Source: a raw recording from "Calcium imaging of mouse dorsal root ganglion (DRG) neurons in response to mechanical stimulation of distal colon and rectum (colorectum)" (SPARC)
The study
The authors record sensory neurons in T12 to S1 DRGs, ex vivo and still connected to the distal colon and rectum, while applying mechanical and chemical stimuli to the gut, to characterise colorectal afferents and map where they lie.

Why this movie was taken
It is one of many recordings collected to find neurons responding to gut stimulation. It shows an S1 DRG of a male mouse, 18.7 weeks, zymosan group (treatment not explained in the record). VGLUT2-Cre drives GCaMP6f in sensory neurons (brighter when calcium rises); only a small share serve the colon. The stimulus, inferred from the file name, is probably graded distension (15 to 60 mmHg); onset times are not recorded. Top: widefield fluorescence, reduced in size. Bottom: the same field aligned, each spot's rise over baseline relative to its surroundings (black none, white 4%), lightly smoothed; it hides field-wide changes, and movement, focus shifts or debris can light it up; rings or crescents are probably dust. The 175 frames are one in 12 of 2100, so brief events can be missed. No time stamps or scale; complete recordings in the series last about 30 to 35 s. The recording was not chosen for its content and may be uneventful.

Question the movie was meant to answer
Do any neurons in this ganglion change their calcium signal during the recording, and if so, which, when and how?

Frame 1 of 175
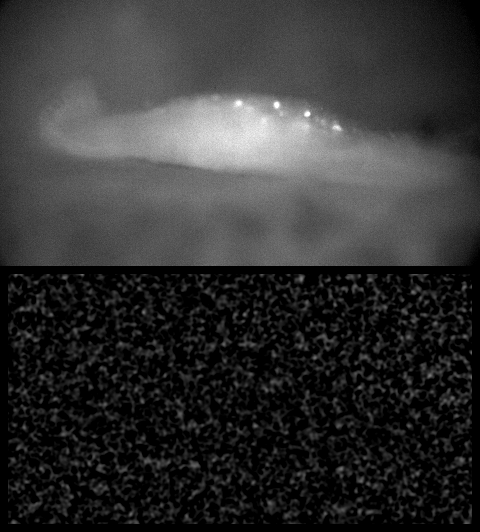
The S1 dorsal root ganglion houses the cell bodies of sensory neurons, each with one axon that splits, one branch running out to tissues such as the colorectum and the other into the spinal cord. It appears here as a spindle-shaped swelling that tapers at both ends into what are probably nerve and root. When the gut wall is stretched, mechanically gated channels in the endings of colonic afferents depolarise them. Spikes travel up the axon and can invade the soma, where voltage-gated channels admit calcium and GCaMP6f brightens. Graded distension, if that is the stimulus, would test which neurons respond and at what pressure; only a few should, since most S1 neurons serve other targets.

The ganglion currently looks quiet: the rise-over-baseline map holds only fine noise, with no soma-sized spot. Four or so compact cells along one margin nonetheless stand out in raw fluorescence, with fainter ones nearby. Because they do not exceed their own baseline, their brightness is not evidence of a response. They may express more GCaMP, sit closer to focus, or hold high resting calcium, perhaps from injury during dissection. Most other neurons blur into the diffuse glow of the ganglion, so weak or deep responses could be missed.

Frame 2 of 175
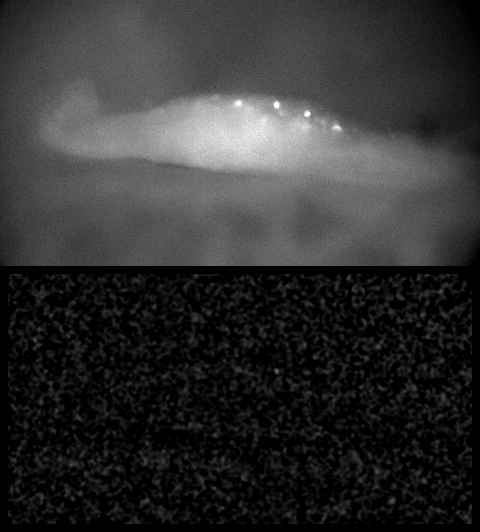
The ganglion remains essentially silent, with no group of neurons raising calcium together as a recruited set of afferents might. The clearest candidate is the second of the four bright marginal cells, counting from the broad middle of the ganglion. A compact speck sits exactly on it in the rise-over-baseline map, roughly 1.5% above baseline and so above the noise but far below the 4% ceiling. The first cell carries at most a trace at noise level; the third and fourth show nothing.

This need not be an onset. The opening frame is noisier and could have hidden a signal of this size, so the cell may simply have started the recording brighter than it is later. If it did just rise, one or a few spikes, possibly spontaneous, could have admitted that little calcium. The raw view cannot decide, because the cores of the brightest cells already sit at the top of its display range. I would not call it a response unless a distinct rise and decay follow.

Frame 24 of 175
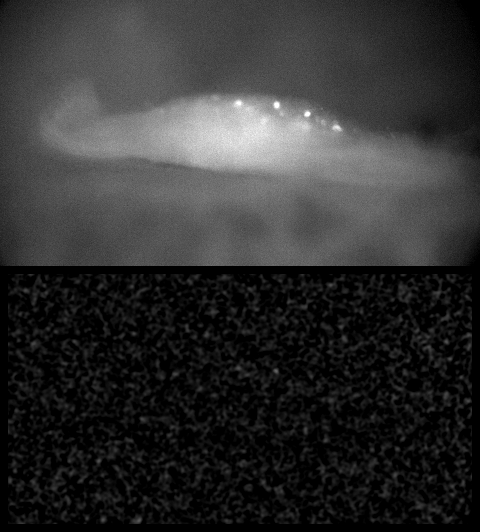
The ganglion stays quiet, with no neuron producing a clear calcium transient and no set of cells recruited together. If the gut is already being stretched, no afferent visible here is responding detectably.

The second marginal cell keeps its weak elevation at the same spot, dipping to near the noise once and then recovering, without building toward the 4% ceiling. The first cell now carries one too, weaker at roughly 1%, through most of the interval. That persistence weakens my earlier suggestion of one or a few spikes: the interval probably spans about 4 s, and in other neurons GCaMP6f signals from single spikes usually fade faster. Two neighbours holding a small, steady level with no visible onset look more like cells that began slightly brighter than their baseline than like afferents that started firing. Slightly raised resting calcium or slow ongoing firing could do this, but so could focus or gradual bleaching. Movement is less likely at this stage, because the tissue is almost perfectly still.

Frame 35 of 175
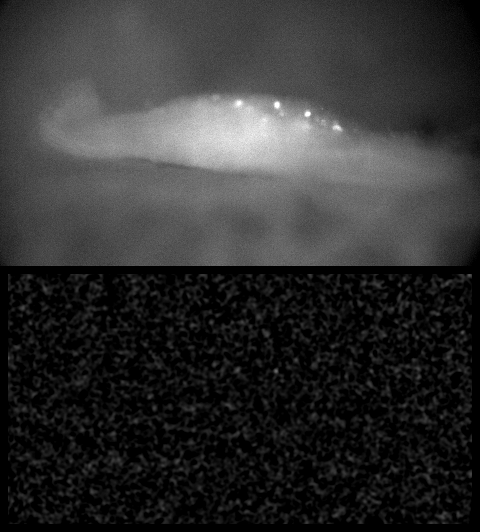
The ganglion moves for the first time while showing no convincing calcium response: no neuron makes a sustained rise, and no group of afferents is recruited. After lying almost still, the tissue shifts by about a tenth of a soma's width, snaps back and begins to shift again, all late in the interval. During that first shift the second marginal cell's weak signal brightens briefly to about 2%, then is back near its earlier level.

A spike or short burst could admit calcium this briefly, since the excursion probably lasted under a second and GCaMP6f is a fast indicator. However, the first marginal cell, which also keeps its weaker elevation, brightens at about the same moment. Two of the brightest, most compact cells changing just as the tissue jolts makes movement or a focus change more likely, although joint firing is not excluded. If this is a distension recording, filling of the gut might have tugged the ganglion, but nothing here identifies the cause. Neither cell yet qualifies as a responder.

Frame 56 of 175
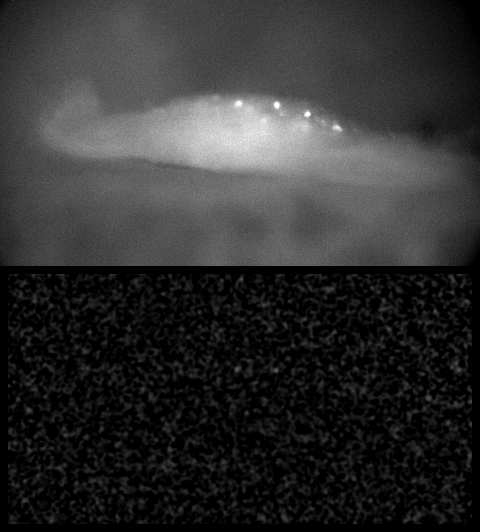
The ganglion stays quiet: over what is probably another 4 s, no afferent shows a clear calcium transient and no group is recruited. The second marginal cell keeps its weak signal, strongest in the first half of the interval, and eases by the current frame to a little over 1%, still above the noise. The first cell holds its own weak elevation for the first half, dips, and is back in the current frame.

The shape of the second cell's signal now matters more than its strength. Calcium entering through voltage-gated channels should spread through a soma and brighten it broadly, but at one moment the rise is a stretched sliver, then a compact spot again. The whole ganglion meanwhile jumps by a fraction of a soma's width early on and creeps back through the interval, so a residual shift lighting one edge of a bright cell explains the sliver better than firing does. The two cells do not flicker strictly together, which loosens my earlier argument from shared timing, but neither qualifies as a responder.

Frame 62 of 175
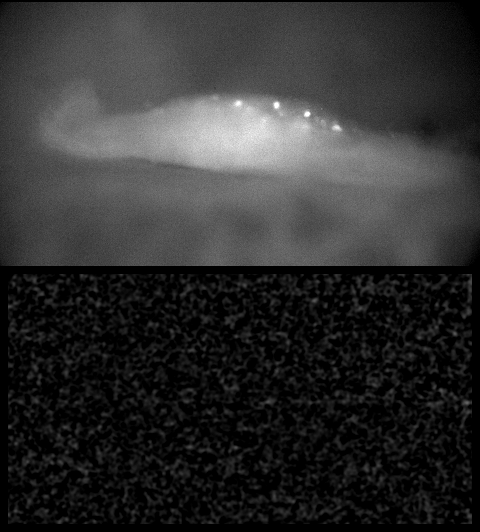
The ganglion remains quiet: over what is probably about a second, no neuron shows a calcium transient and no afferents are recruited together. The second marginal cell's weak signal lingers as a speck, then becomes indistinguishable from noise by the current frame, and the first cell's fainter one is lost too. Both cells still look just as bright in raw fluorescence.

Pumps and exchangers clearing calcium after firing could produce such a fade, but no clear rise preceded it, and it is no larger than the earlier flicker. The bright cells also sit very slightly displaced in the raw view, which fits a small tissue shift altering the signal at their edges, although it does not prove one. The loss shows that the elevation was not permanent, but it does not make either cell a responder. Any gut-driven firing now is absent, too weak, or hidden in deeper, blurred neurons.

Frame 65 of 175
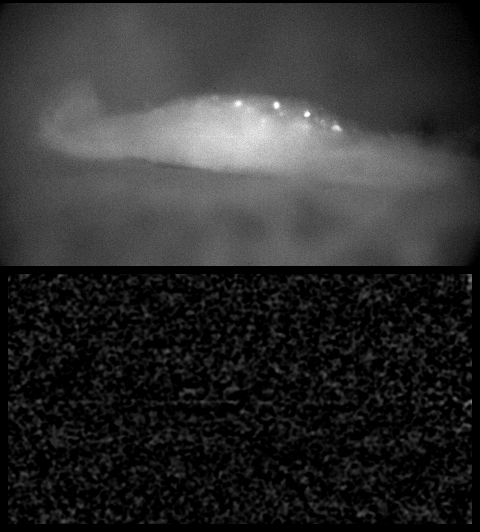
The ganglion stays quiet over what is probably about half a second: no soma makes a clear calcium transient. The second marginal cell hovers at the edge of the noise and the first shows nothing distinct. So little signal argues against strong sustained firing in either, though it cannot exclude isolated spikes.

The only new pattern is a set of faint, short streaks across the broad middle of the ganglion, just above a thin straight line that runs on beyond the tissue. Calcium entering a neuron should fill a rounded soma, so streaks this flat and weak are unlikely to be recruited afferents; the line is probably a camera seam exposed by slight tissue movement. A deep neuron beneath the streaks cannot be excluded, but it would need to show a compact rise and decay.

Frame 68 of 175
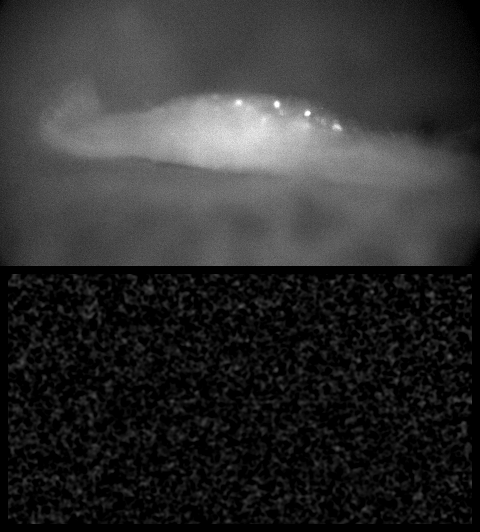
The ganglion stays quiet over what is probably another half second: no soma raises its calcium clearly. The second marginal cell retains a trace just above the noise, and the first shows no lasting signal. The streaks across the broad middle of the ganglion fade into the noise, and the straight line beneath them weakens with them. In the raw view the bright marginal cells move slightly as a group.

A fading calcium signal could also disappear this fast as pumps and exchangers clear the ion. But the streaks never became a compact, soma-shaped rise, and they faded together with a line that extends beyond the tissue. That strengthens the case for a small, passing tissue movement and leaves little reason to suspect a deep neuron there. If the gut pulled on its attached nerve it could move the ganglion this way, but nothing here identifies the cause, so the movement is not evidence of distension.

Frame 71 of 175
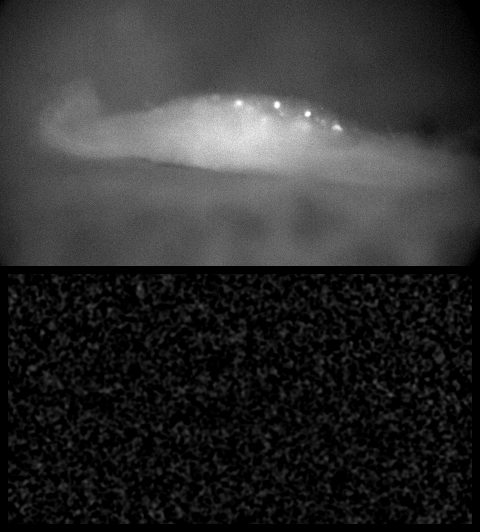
The ganglion does not visibly change over what is probably another half second: no soma raises its calcium above the noise, and the second marginal cell's trace sinks into it. The streaks and the straight line across the broad middle stay absent, as expected if they came from a passing movement. The bright marginal cells sit very slightly displaced together in the raw view without brightening relative to baseline, so the tissue is still moving a little.

This silence says more about the visible somata than about the colonic afferents as a whole. In intact mouse DRG imaged in a closely related preparation, GCaMP6f resolved single spikes in the soma at up to 4 Hz (PMC6513768), so spikes that reach a focused soma can be seen in good conditions. Here most somata are blurred into a bright glow that dilutes such signals, frames are sparse, and a spike can also pass the axon's branch point toward the cord without fully invading the soma. Strong, sustained firing in the few focused cells is unlikely at this moment.

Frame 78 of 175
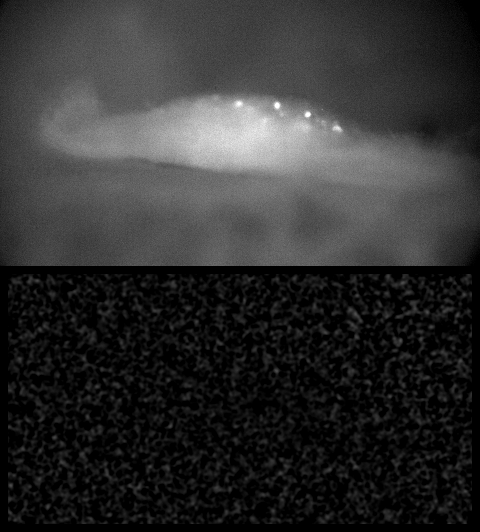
The ganglion remains without a convincing response over what is probably just over a second, but the second marginal cell regains its weak signal. A compact speck reappears at that cell, stays through the middle of the interval and is fainter by the current frame, throughout far below the 4% ceiling. No group of afferents is recruited with it, and the first marginal cell shows no distinct signal.

Renewed spontaneous firing could admit this little calcium and fade as pumps clear it. But the cell's raw fluorescence does not visibly rise, and all the bright marginal cells have shifted slightly together, so a signal that comes and goes in one of the sharpest cells still fits tissue movement at least as well. Its return does show that the earlier loss was not permanent. A faint slanted streak also appears in the current frame, but it lies outside the ganglion, so it is not a sensory neuron responding.

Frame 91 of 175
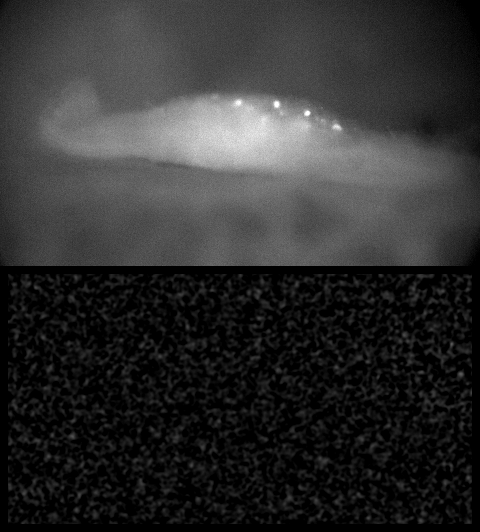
The ganglion stays quiet over what is probably a little more than two seconds: no soma raises its calcium clearly, and no afferents are recruited together. The second marginal cell's returning speck fades unevenly, flickering a few times at the edge of the noise, and the first cell shows nothing lasting. The slanted streak outside the ganglion also disappears.

Pumps and exchangers could have cleared a small calcium load by now, so the fade alone does not decide between weak firing and movement. All four bright marginal cells hold a shifted position for most of the interval and swing back together near its end, with no matching signal. Movement of this size therefore does not always produce the speck, which leaves its cause open. With the recording about half over, no visible neuron qualifies as a gut responder; since stimulus onset is unknown, this silence could mean no stimulus yet or no responsive cell in focus.

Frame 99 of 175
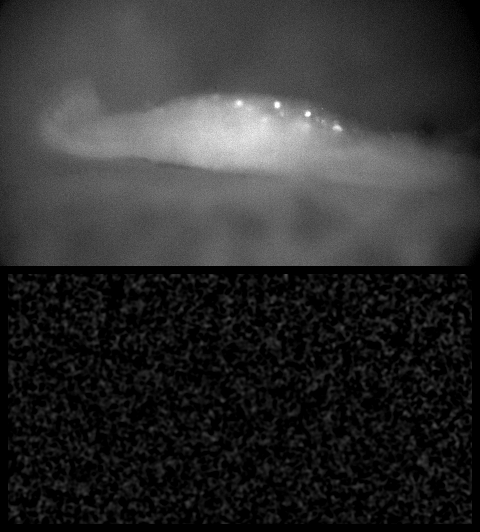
The ganglion stays quiet over what is probably about a second and a half: no soma makes a clear calcium transient and no group of afferents is recruited. The second marginal cell is silent at first, then shows a small speck for about two frames before losing it again; the first cell shows nothing. Ongoing firing strong enough to hold the second cell's calcium up is unlikely.

A spike or two could leave so brief a signal, but the speck is slightly drawn out to one side and appears as the whole row of marginal cells slides together, so movement is the likelier cause. Just before it, the straight line across the tissue faintly returns and fades, again marking a small movement rather than neuronal activity.

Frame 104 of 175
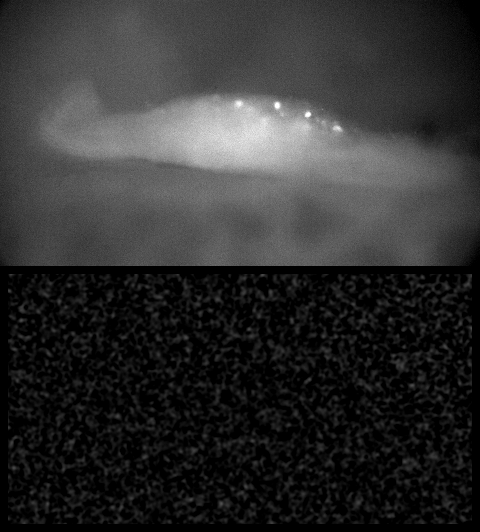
The ganglion drifts over what is probably just under a second, and no neuron makes a convincing calcium rise or joins a recruited group. The third marginal cell shows a faint, elongated speck of about 1% around the middle of the interval, weakening by the current frame, while the first and second stay silent.

A few spikes could load the third cell this little, but calcium should fill its round soma rather than draw out a streak, and all four cells are sliding together at the time. Movement is therefore likelier. A strong burst is unlikely to have slipped between frames. They are probably about 0.2 s apart, and in other sensory neurons the calcium left in a soma by a burst usually takes longer than that to clear, so some of its decay should still be visible. Lone spikes, and firing in deep, blurred neurons, remain untested.

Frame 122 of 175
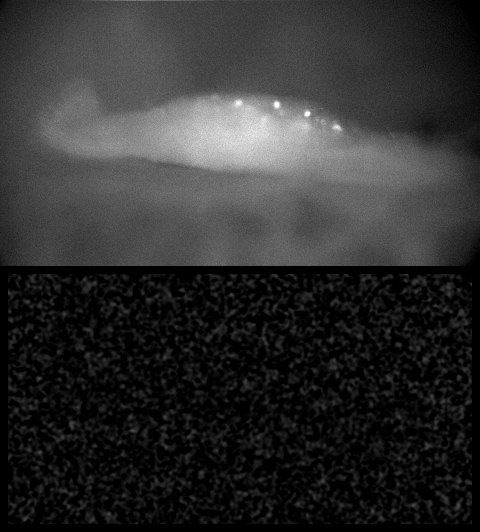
The ganglion stays quiet over what is probably a little more than three seconds: no soma makes a clear calcium rise, no group of afferents is recruited, and the second marginal cell's weak signal remains absent. The third cell's faint speck recurs once or twice at noise level. The tissue does not merely drift: the marginal cells slide together and later jerk back and forth. The second cell's outline is also a few percent broader than at the start, which suggests that this part of the ganglion is slipping out of focus.

The length of this silence adds a little. Pelvic colorectal afferents that end in the muscle adapt slowly to maintained distension (PMC6288476), so a well-driven one among the focused cells should have had time to build up calcium. Near threshold, however, such afferents may fire only a few spikes in seconds (PMC6513768). Either the gut is not being stretched now, or these cells do not serve the stretched region or respond too weakly. The ganglion's diffuse glow shows no evident rise, giving no sign of a large shared response among deeper neurons, though scattered ones could be lost in it.

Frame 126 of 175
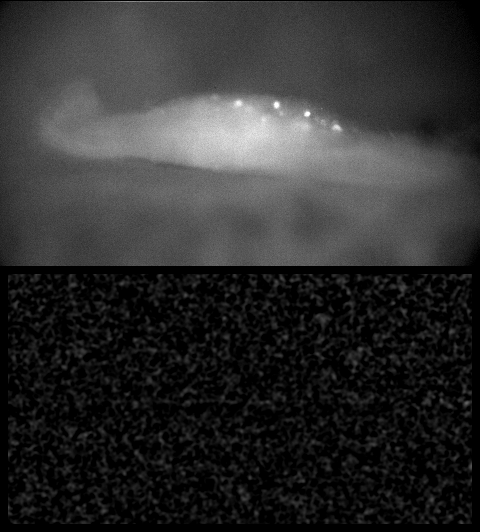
The ganglion stays quiet over what is probably about 0.7 s: no soma raises its calcium above the noise, no group of afferents is recruited, and all four bright marginal cells, including the second, remain silent relative to baseline. In the current frame two vague, faint patches appear beyond the margin that carries the bright cells. They lie outside the ganglion, where there are no sensory somata to fill with calcium, and are barely stronger than the surrounding flicker, so they are not responding neurons. The straight line across the tissue may also be faintly back, which would fit another small movement.

The silence therefore extends without changing its meaning. Somatic calcium reports only spikes that reach and sufficiently load the cell body, so the sharply focused cells are probably not firing strongly, while weak firing or activity in deeper neurons remains possible.

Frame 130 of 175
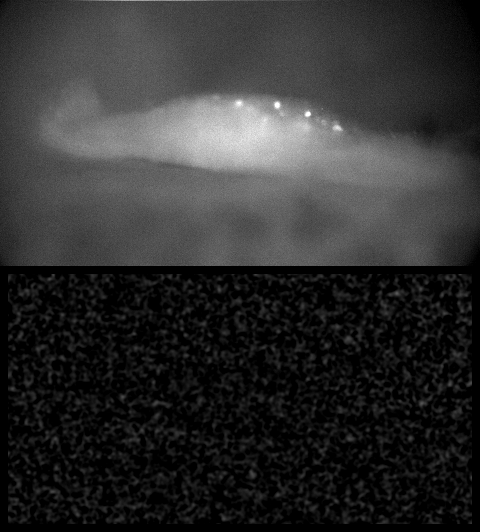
The ganglion does not visibly change over what is probably another 0.7 s: no soma raises its calcium above the noise, no group of afferents is recruited, and the second marginal cell stays silent. The two vague patches outside the ganglion have faded, and the trace of the straight line across the tissue is lost too, so neither marked lasting activity. The four bright marginal cells shift together without brightening relative to baseline, which again fits tissue movement.

With no build-up above baseline, none of the focused cells gives a sign of sustained firing. Their steady look in the raw view adds nothing, because the brightest cores are already at the top of its display range. Nor does the silence show that the cells are unresponsive: with stimulus onset unknown, they may be unstimulated, serve other targets, or fire too sparsely to load the soma detectably.

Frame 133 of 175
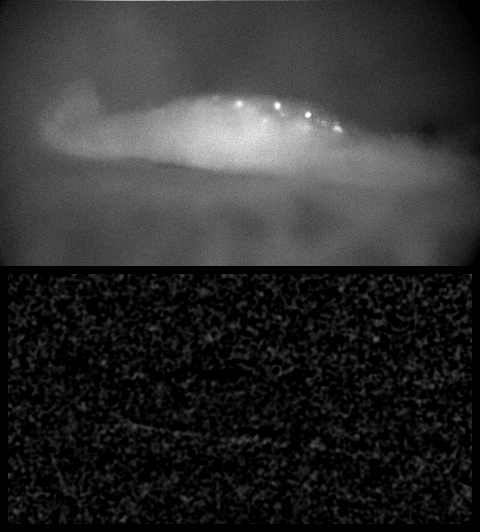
The ganglion is moving or tilting rather than firing: over what is probably about half a second, no soma clearly fills with calcium and no group of afferents is recruited. The second marginal cell shows a weak change again, first as a crescent on one side and then as a faint ring around a dark centre, while its image broadens. Calcium entering through voltage-gated channels should brighten a small soma throughout, so a bright rim with a dimmed middle fits the cell's light spreading as it shifts or defocuses. Calcium confined beneath the membrane is a poor alternative, because it normally spreads inward well within this time. The third cell carries a faint speck, only just above the noise.

A faint curved line also builds up along the ganglion's opposite margin, and the marginal cells shift together in the raw view. An edge and a cell changing together strengthens the case for tissue movement. It also makes movement likelier for some of the second cell's earlier flickers, without proving it. A pull from the gut could contribute, but nothing here shows one.

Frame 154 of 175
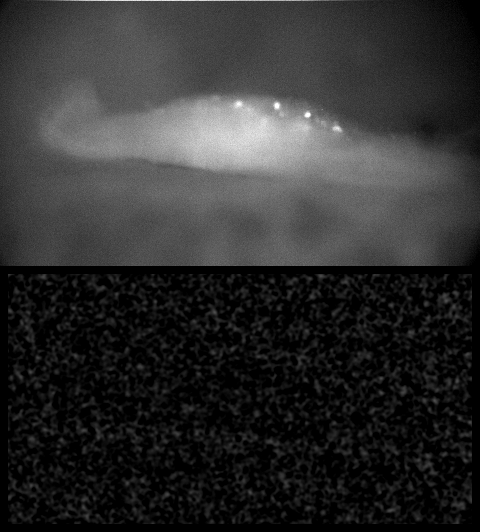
The ganglion most likely stays tilted or slightly refocused for what is probably about 4 s, then returns; no recruited group of afferents shows a convincing calcium response. The second marginal cell keeps a weak crescent around a dimmed centre, and the curved line along the opposite margin persists with it. The first and second cells broaden by 6 to 8% while the third stays slightly sharper than at the start, and the row of cells is slightly rotated, so one part of the ganglion seems to have left focus while another gained.

The third cell meanwhile holds a compact speck, peaking near 1.7% early and again late. Taken alone, that could be a small calcium load from repeated spikes, since it looks more like a filled soma than the crescent does. But both cells and the tissue edge lose their signals together by the current frame. Pumps and exchangers clear each neuron separately and would not erase a margin. A shared tilt explains all three better, although weak firing in the third cell cannot be ruled out. Nothing identifies the gut as the cause.

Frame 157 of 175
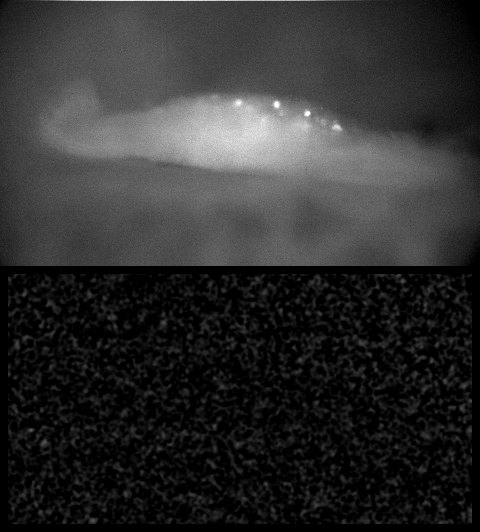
The ganglion stays quiet over what is probably about half a second: no soma raises its calcium above the noise, no group of afferents is recruited, and neither the second and third marginal cells nor the opposite margin regain their weak signals. Had the third cell's speck been firing driven by a held stretch, calcium should have kept entering while the stretch lasted, so this silence argues against a response that is still going on, though not against a few earlier spikes or a stimulus that has just ended.

The four bright marginal cells and the ganglion's outline again shift together, yet nothing lights up relative to baseline. Since the rise is measured after alignment, a simple sideways shift is largely corrected; tilt, deformation or a focus change is not. That contrast supports tilt or refocusing as the cause of the signals just lost. Weak firing and activity in deep, blurred neurons remain untested.

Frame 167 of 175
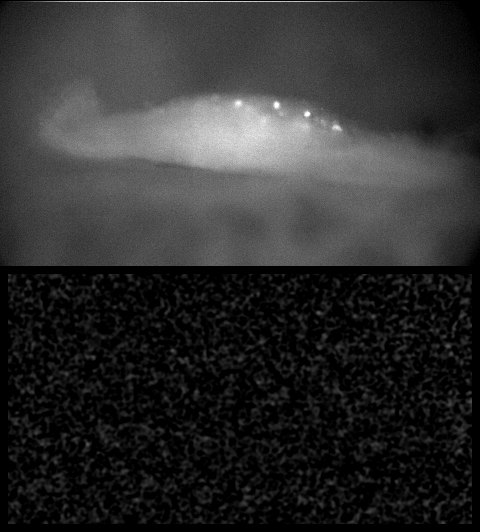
The ganglion shows no convincing response over what is probably just under two seconds: no soma makes a clear calcium rise and no group of afferents is recruited. Early on the second marginal cell shows a small streak for a frame or so, and later the fourth carries a faint trace near the noise; both are gone by the current frame. A few spikes could do this, but the streak comes as the whole row of cells rebounds from a shift, so movement is likelier.

The silence of these cells needs a caveat. If their brightness reflects high resting calcium, as after dissection injury, their GCaMP6f may already be close to saturated, and further calcium entry would add little light. The conclusion that the focused cells did not fire strongly holds only if their indicator, and the camera, had room to brighten. In other work, colonic zymosan turns some mechanically insensitive afferents responsive (PMC6288476), but with so few cells in focus, this silence says nothing about whether that occurred here.

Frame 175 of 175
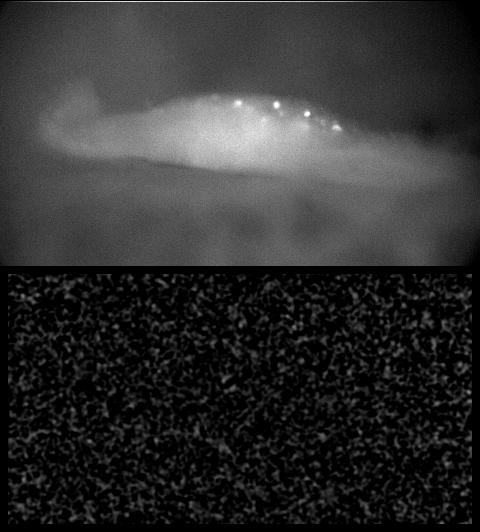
The ganglion ends the recording quiet: over what is probably about a second and a half, no soma fills with calcium, no group of afferents is recruited, and the bright marginal cells show no distinct rise. In the last frame the fine grain strengthens everywhere at once, inside the ganglion and beyond it where there are no somata. That is noise, probably from less averaging at the end of the recording, not a late burst of firing.

Across the sampled frames, then, no neuron qualifies as a gut responder. The first and second marginal cells began about 1 to 1.5% above their later level and slowly lost it over the first half, with flickers but no onset. The third held a faint speck for several seconds late on, while the tissue was tilted or refocused. A few spikes remain possible. The ganglion may contain no colonic afferents in focus, may not have been stimulated, or may have responded in deep, blurred or indicator-saturated cells, so this silence does not show that S1 lacks gut-sensitive neurons.

